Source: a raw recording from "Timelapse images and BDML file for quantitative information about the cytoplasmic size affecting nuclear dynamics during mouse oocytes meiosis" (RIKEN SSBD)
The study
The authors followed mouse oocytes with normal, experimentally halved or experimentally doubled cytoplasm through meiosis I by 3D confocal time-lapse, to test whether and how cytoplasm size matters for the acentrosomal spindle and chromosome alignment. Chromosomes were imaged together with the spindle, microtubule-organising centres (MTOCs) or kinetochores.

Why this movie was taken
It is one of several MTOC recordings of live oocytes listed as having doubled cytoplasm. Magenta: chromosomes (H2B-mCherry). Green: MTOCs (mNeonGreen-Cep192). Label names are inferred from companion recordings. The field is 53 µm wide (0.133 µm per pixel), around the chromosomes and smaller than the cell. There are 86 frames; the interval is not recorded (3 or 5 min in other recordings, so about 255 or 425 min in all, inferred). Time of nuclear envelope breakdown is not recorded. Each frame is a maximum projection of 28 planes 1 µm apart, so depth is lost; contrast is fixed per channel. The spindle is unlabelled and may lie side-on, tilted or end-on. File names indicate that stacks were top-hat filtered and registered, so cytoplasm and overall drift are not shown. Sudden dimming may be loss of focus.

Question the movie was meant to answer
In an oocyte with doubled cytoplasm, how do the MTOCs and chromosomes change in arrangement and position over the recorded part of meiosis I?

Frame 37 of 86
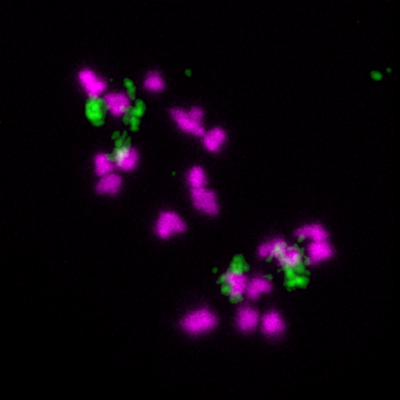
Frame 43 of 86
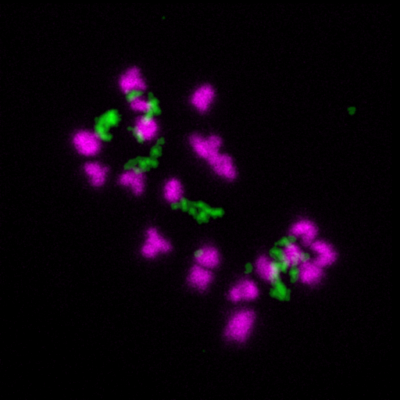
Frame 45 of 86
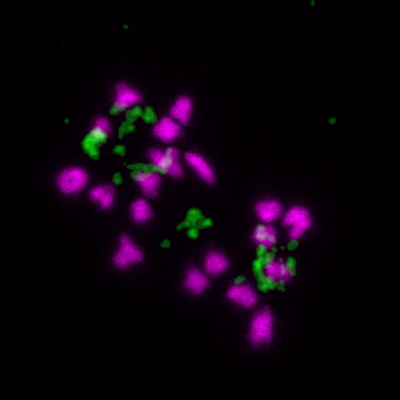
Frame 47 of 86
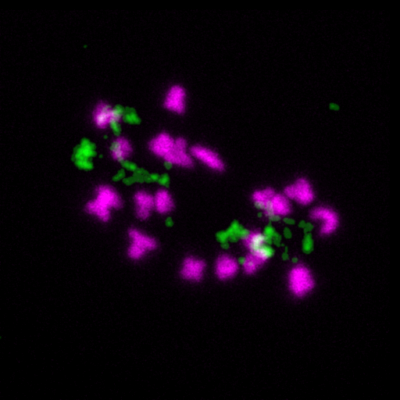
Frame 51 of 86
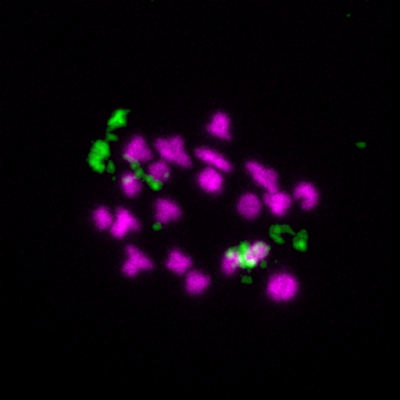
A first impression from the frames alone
One MTOC leaves its pole, crosses to the midplane as a stretched ribbon, then returns to the same pole. Seen: the inner Cep192 strand parts from the first pole after about frame 40, lies near the midplane as a ribbon roughly 7 µm long at frames 42-43, rounds up, moves back and rejoins the first pole by frame 49. It passes through an area with few bivalents. Known: unsorted MTOCs in mouse oocytes are moved by kinesin-5 and dynein. Inference: lengthening on the way out and rounding on the way back suggest a tug between two sides, with a lasting link to the home pole. Failed sorting that corrects itself is not explained by the background. Depth is lost, so an arc over the spindle's near face could look similar.

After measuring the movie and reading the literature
A spindle-pole fragment wanders to mid-spindle and returns
In one mouse egg with doubled cytoplasm, a sizeable clump of pole-forming material beside one spindle pole moved, in the flattened image, to halfway between the two poles and then rejoined the same pole; this was the opposite pole from the one the first reader named.

Only projections of one oocyte show this event, so whether it is movement in three dimensions, what drives it, and whether doubled cytoplasm matters could not be tested.

During meiosis I the mouse oocyte builds its spindle poles by sorting many acentriolar MTOCs to two ends. The lead says that one MTOC left the first pole, crossed to the midplane as a ribbon and came back. The trip is there, but the pole is wrong.

By frame 36 the second (lower-right) pole consists of a large cluster and a smaller neighbour 7.6 um away. The neighbour travels: its position along the pole axis goes from 0.88 to 0.51 at frames 43-44 and back to 0.80 at frame 47, when it touches the second-pole cluster; it then merges. Its displayed signal is steady and it is a separate object until then. The first pole's inner strand is visible at its own pole throughout. The ribbon is longest, 7.0-7.4 um, and closest to the axis direction at frames 42-43, then rounds up to 4.1-4.4 um; it was already 6.5 um long at frame 36.

The same oocyte was also deposited as Figure3A_doubled (correlation 0.99) with different processing, and the trip is there too. That argues against filtering or registration as the cause, but it is neither a second case nor a test of depth. Among independent oocytes the trip occurs in 1 of 2 that can be scored: not in L1. L13 is too fragmented and the control too sparsely sampled.

Projection could have produced or exaggerated it. Projected pole separation falls from 31.5 to 24.6 um over frames 41-47, the chromosome distribution shifts, and the first pole's strand also spreads inward to about 0.35 of the axis at frames 44-48. These go against a lone, clean excursion. In favour, the ribbon moves out over frames 38-41 while pole separation hardly changes, and a one-way tilt does not readily give an out-and-back path. I favour temporary loss of polar position by a fragment not yet secured (about 65%) over projection alone (about 25%).

A tug between two sides or a lasting link to the home pole is inference; no microtubules are labelled and no continuous strand is seen.

The nearest paper opened, PMC4501430, describes MTOC ribbons, KIF11-dependent distribution and sorting; PMC5797964 describes MTOCs scattered along the spindle and slowly sorted. What remains as possibly new is one return trip. Two close papers and the likely source could not be read. This is a clear single example of modest interest; tracking in the z-stacks would settle the depth question.

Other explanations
(1) Projection or rotation illusion: constant 3D distance from the home pole (about 25%). For: depth is lost; pole separation falls 31.5 to 24.6 um over f41-47; the first pole's strand spreads inward and chromosome percentiles shift at f44-48. Against: pole separation changes one way while the ribbon goes out and back; it moves out over f38-41 with pole separation nearly constant; roll about the axis cannot change axial position. Not excluded, because no 3D test could be run.

(2) General loosening of both poles during rearrangement, of which this is the most visible part (about 30%; overlaps with the best explanation). For: the first pole's strand also spreads inward in f44-48. Against: only this object becomes isolated at the midplane.

(3) Identity swap (under 3%). Against: a separate object in every frame f36-46, first touching the second-pole cluster in f47; steady signal.

(4) The first pole's inner strand, as the lead says (under 2%). Rejected: both are separate objects in the same frames.

(5) Filtering or registration artefact (under 2%). Against: present in the differently processed copy. Both copies are projections, so that copy does not test rival 1.

(6) Caused by doubled cytoplasm (untested; no usable control).

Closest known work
Nearest opened: PMC4501430 (three-step MTOC fragmentation, 2015; opened by keyword). Same: MTOC ribbons, fragmentation and sorting into two poles by KIF11 and HURP. Differs: its ribbons form along the nuclear envelope, and the passages read describe no return trip. Left as possibly new: one out-and-back trip of a pole-side fragment.

PMC5797964 (HSET and spindle assembly, 2018; opened by keyword): aMTOCs scattered along a bipolar spindle and slowly sorted. Same: MTOCs in mid-spindle are normal. Differs: distributions at set times, no individual out-and-back tracks in the passages read.

PMC12457643 (Kif11 haploinsufficiency, 2025; opened by keyword): same Cep192 marker, 3D kymographs, sorting depends on KIF11 dose; no excursion in the passages read.

PMC7253481 (Prc1 and kinetochores, 2020; opened by keyword) and PMC12214816 (MPS1, 2025; opened by keyword): bipolarization; no excursion in the passages read.

PMC8024892 (stable attachments restrict MTOC position, 2021) and PMC3010075 (HURP permits MTOC sorting, 2010): not available, not read; the likeliest places for a similar report.

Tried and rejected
Rejected: origin at the first pole; identity swap; repeated frames, saturation and filtering; Figure3A_doubled as an independent repeat. Looked for repeats in L1, L13 and the control: none found, but only L1 was scorable, by eye. Dropped from my first version: stability of the second-pole cluster as evidence (circular) and the biased f48 values. Tracking used per-frame seeds chosen by eye from a check, then measured automatically; it was not blind. Searches for reversible MTOC movement found nothing closer.

